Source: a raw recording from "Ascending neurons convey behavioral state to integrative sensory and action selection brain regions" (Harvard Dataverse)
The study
A screen of ascending neurons, which run from the fly's ventral nerve cord to the brain. Sparse driver lines label a few such neurons each; axons were imaged by two-photon microscopy while tethered adult female Drosophila behaved on a ball, spontaneously or after CO2 puffs, to compare fluorescence with behaviour. Lines label different neurons and are not controls for each other.

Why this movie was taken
It represents one of 50 lines. SS41605 split-Gal4 drives OpGCaMP6f (cyan, calcium) and tdTomato (red, activity-independent); overlap looks whitish. Top: side camera, fly facing right, scale unknown. Bottom: synchronized cross-section of axons in the neck connective, about 0.13 µm/pixel horizontally, vertical scale unknown. White outlines and magenta numbers are burned-in axon ROI marks and can hide axons. It runs 0-9.97 s at 30 frames/s; the two-photon image updates only about 4.3 times/s. No puff is recorded here; one ended about 3.1 s before the start. The excerpt (seconds 16-26 of a 150 s composite) was picked automatically, cropped and shrunk. It is a noisy, compressed rendering, not dF/F: speckle can mask small changes, and black or warped margins are probably padding or motion correction.

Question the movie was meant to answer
Does fluorescence in these axons change with what the fly is doing, and if so with which behaviour?

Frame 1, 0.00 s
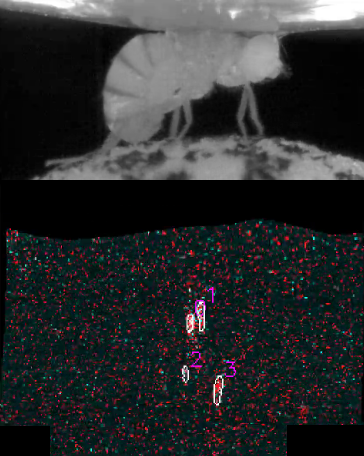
Ascending neurons carry reports from the fly's ventral nerve cord, where leg, abdominal and other motor circuits lie, up to the brain, which can use them to track what the body is doing. Their axons pass through the neck connective, seen here in cross-section, so each small outlined profile is a cable caught between its source and its target. When such an axon fires, voltage-gated channels admit calcium, which binds OpGCaMP6f and makes it brighter. tdTomato ignores calcium, so it marks the axon and exposes movement: a real response should raise GCaMP relative to tdTomato, whereas tissue shifting through the focal plane should change both. The indicator outlasts individual spikes, so it reports bouts of activity, at about four samples per second.

The tethered fly appears to be standing, with its visible front and middle legs on the ball, a hind leg stretched backward and its abdomen curved down close to the surface. One frame cannot rule out slow movement. tdTomato dominates in axon 3 and in the profile beside axon 1, and no axon shows strong GCaMP signal, consistent with low calcium, although speckle could hide weak activity. The CO2 puff ended about three seconds ago, so this posture may not be an undisturbed resting state. The test is whether GCaMP rises with a particular action.

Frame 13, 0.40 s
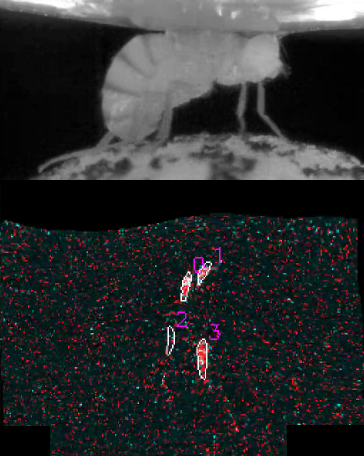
The fly goes from near-standing to stepping. Its front legs draw together and then one reaches forward, while the visible middle leg ends up swept back against the abdomen. The ball's surface slides rearward mainly at the end, as expected when stance legs push the body forward, so this is probably the start of a forward walking bout.

The neck connective moves too: the axons are displaced one way, then well back past their starting position by about 0.33 s, changing shape as they go. The likely cause is body and muscle forces transmitted to the nerve tissue, though the slow imaging cannot order this against individual steps. Axons 0 and 3 now show more extensive tdTomato signal, with no clear matching gain in GCaMP. Because tdTomato ignores calcium, better alignment with the imaging plane explains this more readily than firing. Axon 2 remains faint. Stepping has begun without a convincing calcium response so far, but indicator lag and speckle leave a small one possible.

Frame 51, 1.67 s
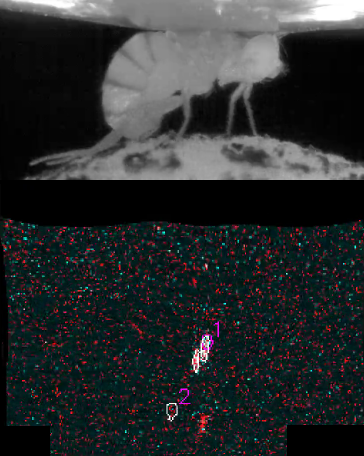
The fly keeps walking forward, but in bursts. Its front and visible middle legs repeatedly swing ahead and then sweep back under the body. The ball is driven rearward in three strong pushes, at about 0.40–0.50, 0.83–1.15 and 1.60–1.67 s, with pauses or brief rolls back toward the head between them. Probably the leg circuits of the nerve cord are cycling, exactly the kind of activity an ascending neuron could report.

The axons do not show a convincing report of it. They shift together by far more than their own width, return close to their 0.40 s position at about 1.03 s, then shift away again. Such reversible group movement suggests that walking forces repeatedly pull and release the neck tissue, though sampling is too slow to match each shift to a step. Axon 3 loses its outline after about 1.2 s, but its tdTomato persists near the image edge, so the axon remains present. Weak GCaMP flecks near axons 0, 1 and 3 do not exceed speckle, and a burned-in label partly hides axon 1. Three strong pushes without a clear GCaMP rise argue against a report of propulsion itself, but not against a small response.

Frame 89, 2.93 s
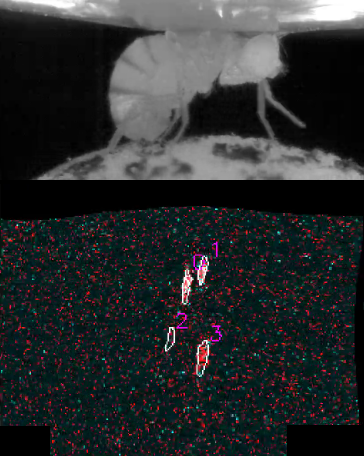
The fly pauses, then resumes with a short push. From about 1.8 to 2.3 s its legs shift only slightly and the ball drifts a little either way. At about 2.33–2.43 s the front legs sweep back under the body as the ball is driven rearward, and the ball then rocks back toward the head. One front leg swings ahead by 2.80 s and is still reaching at 2.93 s, with the abdomen drawn slightly forward, while the ball rocks rather than turning steadily. This is probably repositioning more than progress.

The pause helps separate mechanics from firing. The axons hold nearly the same position through it, start to shift by 2.73 s, and are displaced as a group and more widely separated at 2.93 s. Neck tissue probably follows posture and body forces rather than every leg movement, since the axons had not yet shifted when the legs first swept back. Axon 3 has regained its outline, with tdTomato dominating, consistent with its return to the tracked area. A small GCaMP fleck in axon 1 near 2.3 s does not persist and is partly obscured by a label. No axon shows a clear GCaMP change as walking stops or restarts, which weakens the case for strong walking-linked activity, though one short pause is limited evidence.

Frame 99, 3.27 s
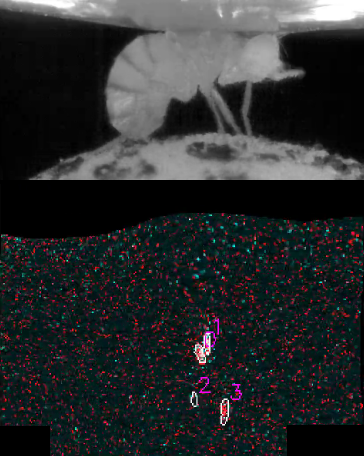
The fly completes a stepping cycle, mostly placing legs before pushing. The reaching front leg lands by 3.03 s, when a hind leg also appears stretched straight back behind the abdomen for a moment. A middle leg then lifts and is planted farther forward by 3.17 s. The ball barely turns until it slides rearward by 3.27 s, as a front leg swings up ahead of the head. Stance legs are probably delivering the push.

The neck tissue shifts far in the single new axon image, which appears by 3.10 s, before that push. All four profiles move together and shrink, and axons 0 and 1 draw closer. Smaller tdTomato areas suggest deformation or changed alignment with the plane, probably from posture and leg loading. GCaMP does not clearly rise inside any outline. Scattered GCaMP-channel flecks above the axons lie outside the tracked profiles and may be tissue brought into view. With no newer sample, any response to the push remains untested.

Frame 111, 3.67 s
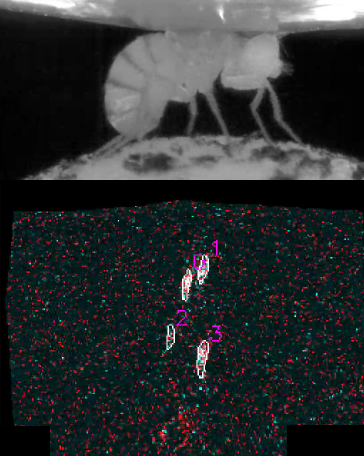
The fly delivers its longest strong push so far, driving the ball rearward until about 3.43 s, and axon 3's calcium then begins to rise. After the push the ball barely turns while stepping continues: a front leg reaches out at 3.47 s and is down by 3.53 s, another reach follows at 3.60 s, and both visible front legs are planted by 3.67 s. This is probably left-right alternation, although leg identity is uncertain, with swings now placing legs more than propelling the body.

In the sample shown by 3.33 s, axon 3 is still strongly tdTomato-dominated. In the next, shown by 3.60 s, its displayed GCaMP has more than doubled without a matching tdTomato gain. The axons have moved far together to nearly where they lay at 0.40, 1.03 and 2.93 s, when axon 3 held little GCaMP, so tissue position does not explain the change. Calcium entry is the likelier cause. It follows the push, but an earlier strong push near 0.4 s brought no rise, so propulsion alone is not sufficient. A tdTomato-rich patch with GCaMP flecks appears below axon 3, probably other labelled tissue. The axons' large move while the ball is nearly still supports posture or leg loading, rather than ball speed, as its source.

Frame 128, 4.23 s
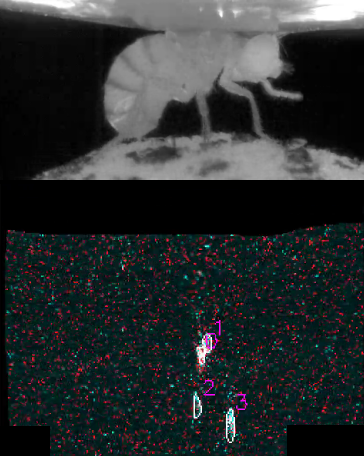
The fly keeps stepping quickly but makes little forward progress, with front-leg reaches at 3.77, 3.93, 4.10 and 4.23 s separated by moments when both visible front legs are planted or drawn together under the head. The ball turns only slowly until about 4.0 s, then rolls toward the head until about 4.13 s before turning rearward again. That reversal is probably a brief backward step, or recoil of the body against planted legs.

The calcium rise in axon 3 now becomes clear. GCaMP, already increased at 3.67 s, outweighs tdTomato by 3.80 s and still does in the next sample, shown by 4.03 s. Axon 0 stays tdTomato-dominated and axon 2 faint, so the change is not shared by all profiles. The first sample comes with little displacement, which favours calcium entry over a shift of the tissue. The second follows a large group shift that brings axons 0 and 1 together, and axon 3's lower tdTomato also contributes to the changed balance. Activity is now likely, but walking had continued for three seconds without it, and it persists here while the ball makes little headway, so neither steady stepping nor propulsion alone explains it.

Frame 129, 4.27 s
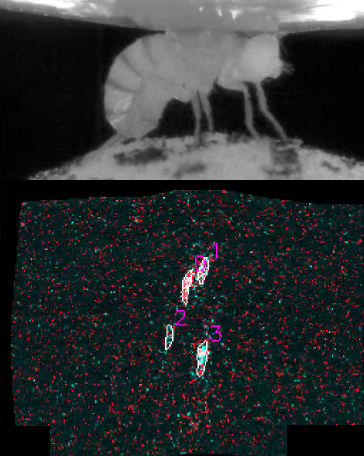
The fly plants the reaching front leg and the ball slides rearward within the same 0.03 s, so the stance legs are pushing it forward. A second middle leg also becomes visible beside the first, probably as the two sides step out of phase.

The new axon sample strengthens the case for calcium entry in axon 3. All four profiles shift far together, axons 0 and 1 separate again, and axon 0 regains a long, strongly tdTomato-labelled profile, as expected if the neck tissue has relaxed or realigned with the plane. Axon 3 nevertheless keeps a compact GCaMP patch, now with some tdTomato at its lower end. Its GCaMP has thus outlasted a large displacement across successive samples, which shift or loss of tdTomato alone explains poorly. Axon 2 also holds somewhat more GCaMP than when the tissue lay in this position at 0.40, 1.03 and 2.93 s, but only at the edge of what speckle could produce. Neither signal can be tied to this push, because axon 3's was already present before the leg landed.

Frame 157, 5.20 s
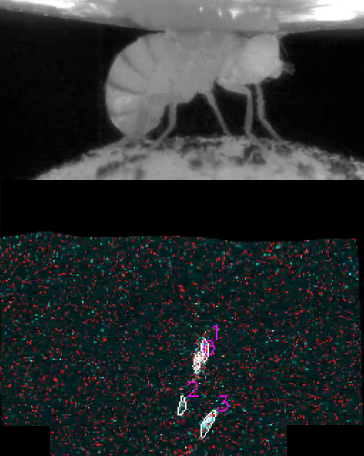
The fly slows almost to a stop, then resumes strong forward stepping. From about 4.37 to 4.67 s its front legs are gradually drawn together under the head while the ball is nearly still. After a short push near 4.7 s, a middle leg is lifted at 4.90 s, a front leg reaches far ahead at 5.04 s, and the ball is driven rearward fastest between about 4.97 and 5.13 s, before slowing by 5.20 s as both front feet are planted.

Axon 3 still holds GCaMP through the slow phase and the restart. The axons barely move between 4.57 and 4.90 s, so this persistence is not easily blamed on displacement, and a GCaMP patch remains after the whole group shifts far by 5.20 s. More than a second and a half of signal probably means renewed firing rather than decay of one brief burst. Because it did not stop when the ball did, a sustained state fits better than individual steps. Axon 2 now brightens too: its GCaMP rises at 4.73 s and further at 4.97 s without a tdTomato gain, beyond what speckle gives, before weakening at 5.20 s. Axon 1 shows some GCaMP flecks from 4.57 s, but the label makes them uncertain.

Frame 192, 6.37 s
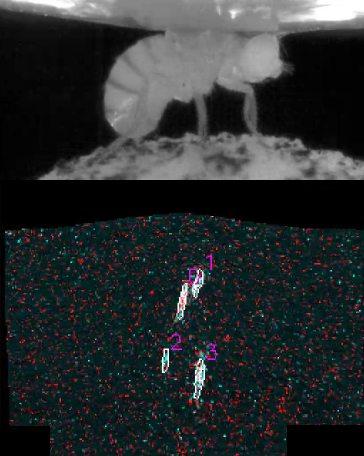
The fly sustains its most continuous forward walking so far, so the leg circuits are probably cycling throughout. The ball is driven rearward through most of the interval, hardest at about 5.40–5.55 and 5.70–5.87 s. A front leg reaches far ahead at 5.60 s, another reach is under way at 6.17 s while a middle leg is also lifted, and by 6.37 s the front legs are drawn together under the head. A hind leg stretches behind the abdomen around 5.60–5.80 s, consistent with propulsive stance.

Axon 3's calcium probably falls partway during this walking and then recovers. Its GCaMP is weaker from about 5.4 to 6.1 s, though still above its level before 3.4 s, and is strong again by 6.37 s. The axons lie displaced during the weak samples, so alignment may contribute, but axon 3 held more GCaMP at a similar position at 4.03 s. A dip during vigorous forward walking counts against a simple report of walking speed or vigour. Axon 2 follows the same course, faint during the dip and clearly GCaMP-labelled at 6.37 s, its second rise. That shared timing makes calcium entry in both axons more likely than chance speckle. Axon 0 remains mainly tdTomato-labelled.

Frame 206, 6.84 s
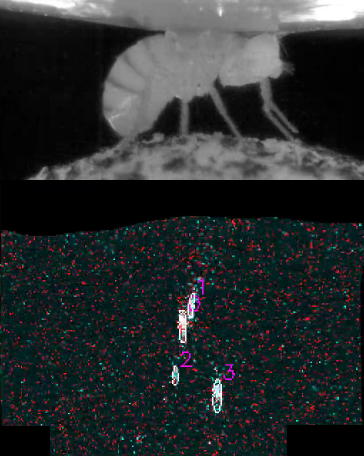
The fly keeps its legs cycling but twice appears to step backward. Until about 6.47 s the ball rolls toward the head and a planted front foot is carried forward with it, while the other front leg is raised ahead. The ball turns rearward again until about 6.70 s, with both front feet down by 6.60 s and another reach by 6.67 s. From about 6.73 s it rolls toward the head once more, and the two front legs are extended together by 6.84 s. Feet carried forward during stance fit backward walking, although recoil of the body against planted legs could add to such short reversals.

Axon 3 keeps GCaMP mixed with tdTomato in both new samples, even after the whole group shifts far and narrows by 6.84 s. Its signal has thus outlasted several changes in leg pattern, which still favours a sustained state. Axon 2 also keeps more GCaMP than it showed early in the movie in both samples, so its increase is not confined to one sample, though it stays weaker than axon 3's. Axon 0 shows no clear calcium rise.

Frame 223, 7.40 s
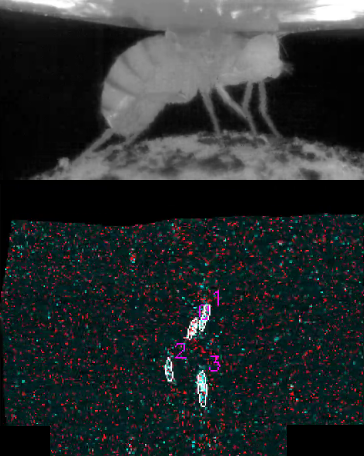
The fly returns to forward stepping. Its front feet sweep back from their extended placement between 6.84 and 7.04 s as the ball turns rearward, ending the brief backward phase, and the ball keeps turning rearward, slowing around 7.2 s, until 7.40 s. One front leg reaches far ahead at 7.04 s as a hind leg stretches behind the abdomen. Another reach is under way at 7.20 s and stays raised at 7.30 s; both visible front legs are planted by 7.40 s. The leg circuits are thus probably still cycling.

Axon 3 keeps its GCaMP through two large, nearly opposite group shifts, most concentrated at one end by 7.30 s. Its calcium has probably remained raised across the change in stepping direction, favouring a sustained state over a directional signal. Axon 2's GCaMP fills most of its outline at 7.14 s, its strongest sample yet, then weakens by 7.30 s. At 7.14 s the tissue lies almost where it did at 0.40, 1.03 and 2.93 s, when axon 2 was faint, and tdTomato has not risen, so calcium entry explains this better than alignment. Axon 0 stays mainly tdTomato-labelled, apart from GCaMP flecks at 7.14 s.

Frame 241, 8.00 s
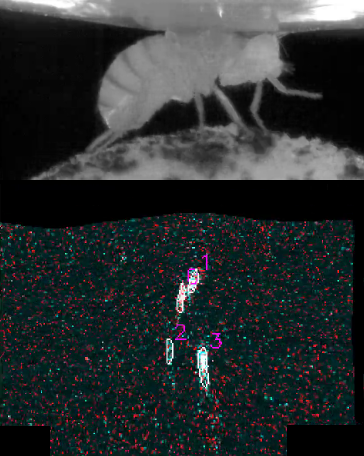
The fly walks clearly forward, its legs cycling through swing and stance. One front leg reaches ahead at 7.50 s and is down by 7.60 s; further reaches follow at 7.80 and 8.00 s, with both front feet planted or drawn back under the head in between. The ball turns rearward throughout, fastest at about 7.83–7.95 s, so stance legs are propelling the body.

Axon 3 keeps GCaMP mixed with tdTomato in all three new samples, while the group shifts far one way, reverses and spreads apart by 7.80 s, then draws together again by 8.00 s. Its calcium has probably stayed raised throughout, and because the signal does not visibly follow individual reaches, a sustained walking or arousal state still fits best. Axon 2 is weak at 7.54 s, shows clear GCaMP at 7.80 s and keeps some by 8.00 s, so its calcium probably remains raised but more unevenly than axon 3's. Speckle and its small profile make each single sample unreliable. Axon 0 remains mainly tdTomato-labelled. The flecks beyond axon 1's end at 7.80 s lie outside its outline and do not establish a response.

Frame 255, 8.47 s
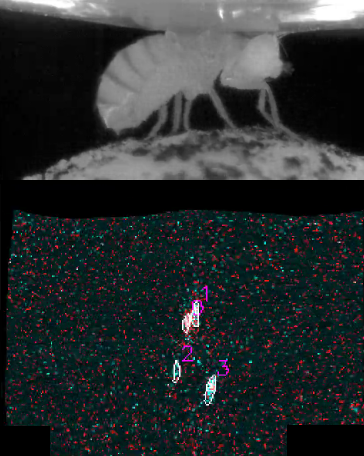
The fly switches from forward to backward stepping, in the largest reversal so far. From about 8.13 to 8.40 s the ball rolls toward the head, and the planted front foot is carried forward with it until 8.24 s while the other front leg stays raised. Both visible front legs are up at 8.30 s and planted by 8.47 s, when the ball has almost stopped and the hind legs have come in closer beneath the body. The ball rolls on while both front legs are off it, so middle and hind legs are probably pushing the body backward. This clearer episode makes the brief backward phases near 6.4 and 6.8 s more believable.

Axon 3 keeps GCaMP mixed with tdTomato in both new samples, although the group first shifts and separates, then moves far the other way and shrinks. Persistence through this reversal weakens a direction-specific role and still fits a sustained state, but two samples are too few to exclude a modest change. Axon 2 also holds GCaMP above its early level in both samples, so it too remains raised through the reversal. Axon 0 remains mainly tdTomato-labelled.

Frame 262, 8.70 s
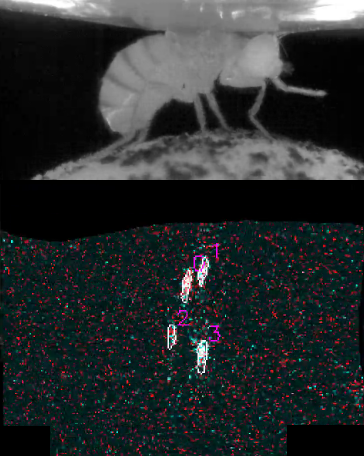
The fly returns from apparent backward stepping to forward stepping. The front legs stay planted until about 8.54 s, then their feet are drawn slightly rearward, while the hind legs sweep from beneath the body to trail behind the abdomen by 8.60 s. Carrying feet backward in stance is what forward propulsion requires, so the backward phase probably lasted only a few tenths of a second. At 8.70 s a front leg swings out far ahead of the head as the other supports the body.

The single new axon sample arrives only at 8.70 s, with all four profiles moved far together and axons 0 and 1 separated and lengthened. Axon 3 keeps GCaMP, densest toward one end, with flecks just beyond its outline that may reflect imperfect tracking or neighbouring labelled tissue. Its calcium has therefore probably stayed raised through another change of direction, favouring a sustained state over a directional signal. Axon 0 remains mainly tdTomato-labelled and axon 2 shows no clear GCaMP. Axon 1's mixed flecks, partly under a label, appear with the realignment and do not establish firing.

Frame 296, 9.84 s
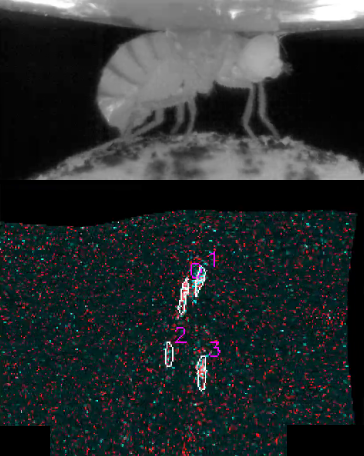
The fly reverses once more, pushes forward briefly, then stops driving the ball, and axon 3's calcium falls at about the same time. As a front-leg reach at 8.70 s ends with both legs drawn under the head by 8.90 s, the ball rolls toward the head from about 8.83 to 9.02 s, probably another short backward step. It is then driven rearward until about 9.25 s, and another reach is under way at 9.27 s. From about 9.35 s the ball barely turns, although the fly still repositions its legs, drawing a hind leg in beneath the abdomen by 9.84 s.

Axon 3 still holds GCaMP at 9.07 and 9.27 s, but it drops to little more than half in the sample shown by 9.40 s, and tdTomato dominates there and again at 9.64 s. The group moves far at 9.40 s, yet by 9.64 s the axons have lengthened and spread much as at 8.70 s, when GCaMP was prominent, so realignment alone explains the loss poorly. Probably firing fell and calcium was cleared, which links axon 3 loosely to a walking or arousal state. Two samples cannot prove this, and the earlier slowing brought no such fall. Axon 2's GCaMP also declines. Axon 1 does the opposite, with its strongest GCaMP at 9.40 s, but a label covers part of it and the tissue has just shifted.

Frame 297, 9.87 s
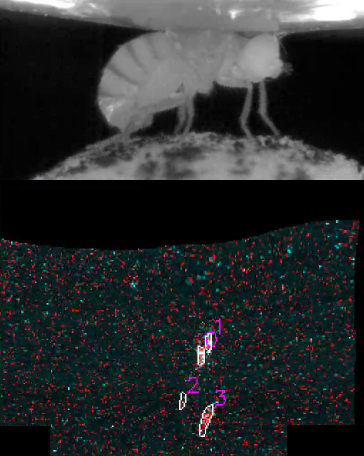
The fly begins to push again: the ball, nearly still until about 9.8 s, is now moving rearward and the planted front feet are carried back with it, while a hind leg is drawn into a different position beneath the abdomen.

Axon 3's calcium has fallen almost to its early level. In the new axon sample tdTomato dominates its outline with little GCaMP, more completely than in the previous two samples, even though the whole group has moved far and axons 0 and 1 have shortened and drawn together. GCaMP stayed visible through comparably large shifts during walking, so reduced firing followed by calcium clearance explains this better than displacement. Three samples after one stop still make only a loose link to a walking or arousal state. Axon 1's GCaMP is no longer prominent, but a label covers part of it, so neither its appearance nor its loss establishes firing. Axon 0 remains mainly tdTomato-labelled, and axon 2 is faint again, as it was early in the movie.

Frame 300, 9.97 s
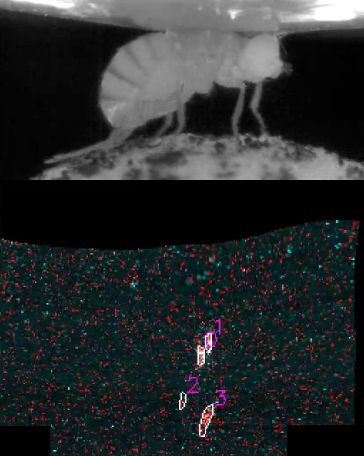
The fly completes a brief push. Both front feet stay planted and are carried rearward with the ball's surface, fastest just after 9.87 s and over by 9.94 s, while one middle leg angles back and a hind leg extends far behind the abdomen. Legs moving together with the ball fit stance muscles driving the body forward, although 0.1 s cannot distinguish renewed walking from a single postural push.

The axon image has not updated, so axon 3's low GCaMP relative to tdTomato was sampled before most of this push. It says nothing about whether firing resumes, and the restart that could best test the link to behaviour lies beyond the excerpt.

Axon 3 is therefore the clearest candidate for behaviour-related calcium: GCaMP rose from about 3.6 s, well into walking, outlasted slowing and reversals, dipped around 5.4–6.1 s and faded near the later stop. Axon 2 changed in a similar way but more weakly. A sustained walking or arousal state fits better than individual steps, but early walking without clear signal, a dip during vigorous walking and only one final fade leave that link tentative. Axons 0 and 1 show no established response.

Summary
Ascending neurons carry reports about the body from the ventral nerve cord to the brain. When their axons in the neck fire, calcium enters and GCaMP brightens, while tdTomato marks the axon regardless of activity. The fly started near standing, was stepping by 0.40 s, paused at about 1.8–2.3 s, then stepped almost continuously, with a strong push at 3.2–3.4 s and a near stop of the ball at 4.4–4.7 s. Its most continuous forward walking came at about 5–6.3 and 6.9–8.0 s. It probably stepped backward briefly near 4.1, 6.4, 6.8 and 8.9 s and more strongly at 8.1–8.4 s. It nearly stopped driving the ball from 9.35 s, and pushed once more at 9.8–9.9 s.

Axon 3 was tdTomato-dominated until 3.33 s. Its GCaMP had more than doubled by 3.57 s, outweighed tdTomato by 3.80 s, and persisted through slowing, reversals and large tissue shifts, with a partial dip at about 5.4–6.1 s. It fell from 9.40 s and was nearly at its early level at 9.87 s, so firing had probably fallen and calcium been cleared. Axon 2 brightened more weakly with a similar time course, clearest at 4.97, 6.37, 7.07 and 7.8–8.5 s. Axon 0 stayed mainly tdTomato-labelled, and axon 1, partly under labels, gave only uncertain flecks. The whole group moved repeatedly, probably because body forces deform the neck tissue.

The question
The movie answers this partly. Fluorescence in axon 3, and more weakly in axon 2, probably changes with what the fly is doing. Both rises hold when samples with the axons in the same position are compared (for axon 3, 0.30, 1.00 and 2.87 s against 3.80, 4.27 and 7.07 s), and axon 0 shows no comparable GCaMP gain, which argues against movement alone.

The behaviour is less certain. A sustained walking or arousal state fits best, since the signals followed neither single steps nor direction. However, neither axon showed a clear signal during walking from 0.40 to 3.3 s, including a strong push near 0.4 s. The signal stayed high when the ball nearly stopped at 4.4–4.7 s, dipped during vigorous forward walking, and faded with only one stop. Axons 0 and 1 show no established response, though speckle and labels could hide a weak one.

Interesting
Axon 3's GCaMP rose more than three seconds after stepping began, just after the longest push so far and after the middle legs had been set farther forward. The neuron might integrate walking over time, report a change in posture or leg loading, or recover from the earlier CO2. Other ascending neurons, the dorsal moonwalker ascending neurons, were active when flies pushed down on the ball with all six legs, rocking it back and forth (PMC6197219), so leg loading is a real alternative to walking. Confidence is low to moderate with one onset. Aligning dF/F to many walking onsets and pushes, with and without puffs, and regressing on ball speed, bout duration and leg posture would separate these.

Axons 2 and 3 rose and fell together. If they are a left-right pair, which I am only guessing, shared activity would fit a report of body state more than of turning. Left and right dorsal moonwalker ascending neurons also covary closely, whereas turning-related A1 descending neurons covary less (PMC6197219). Axon 2's weaker, more uneven signal could be real or could reflect its smaller profile. Confidence is low to moderate. Tracing the axons and comparing each with ball yaw at higher signal-to-noise would test it.

The neck tissue moved far even when the ball was nearly still (3.57 s), yet held steady through about a second of vigorous walking (5.2–6.1 s), and its shifts did not scale with ball speed. Posture, leg loading, or abdominal or gut movement could drive this. That the tissue moves is certain; its cause is not. Faster tdTomato imaging with leg and abdomen tracking could identify it, and would also show how well motion correction protects calcium measurements.

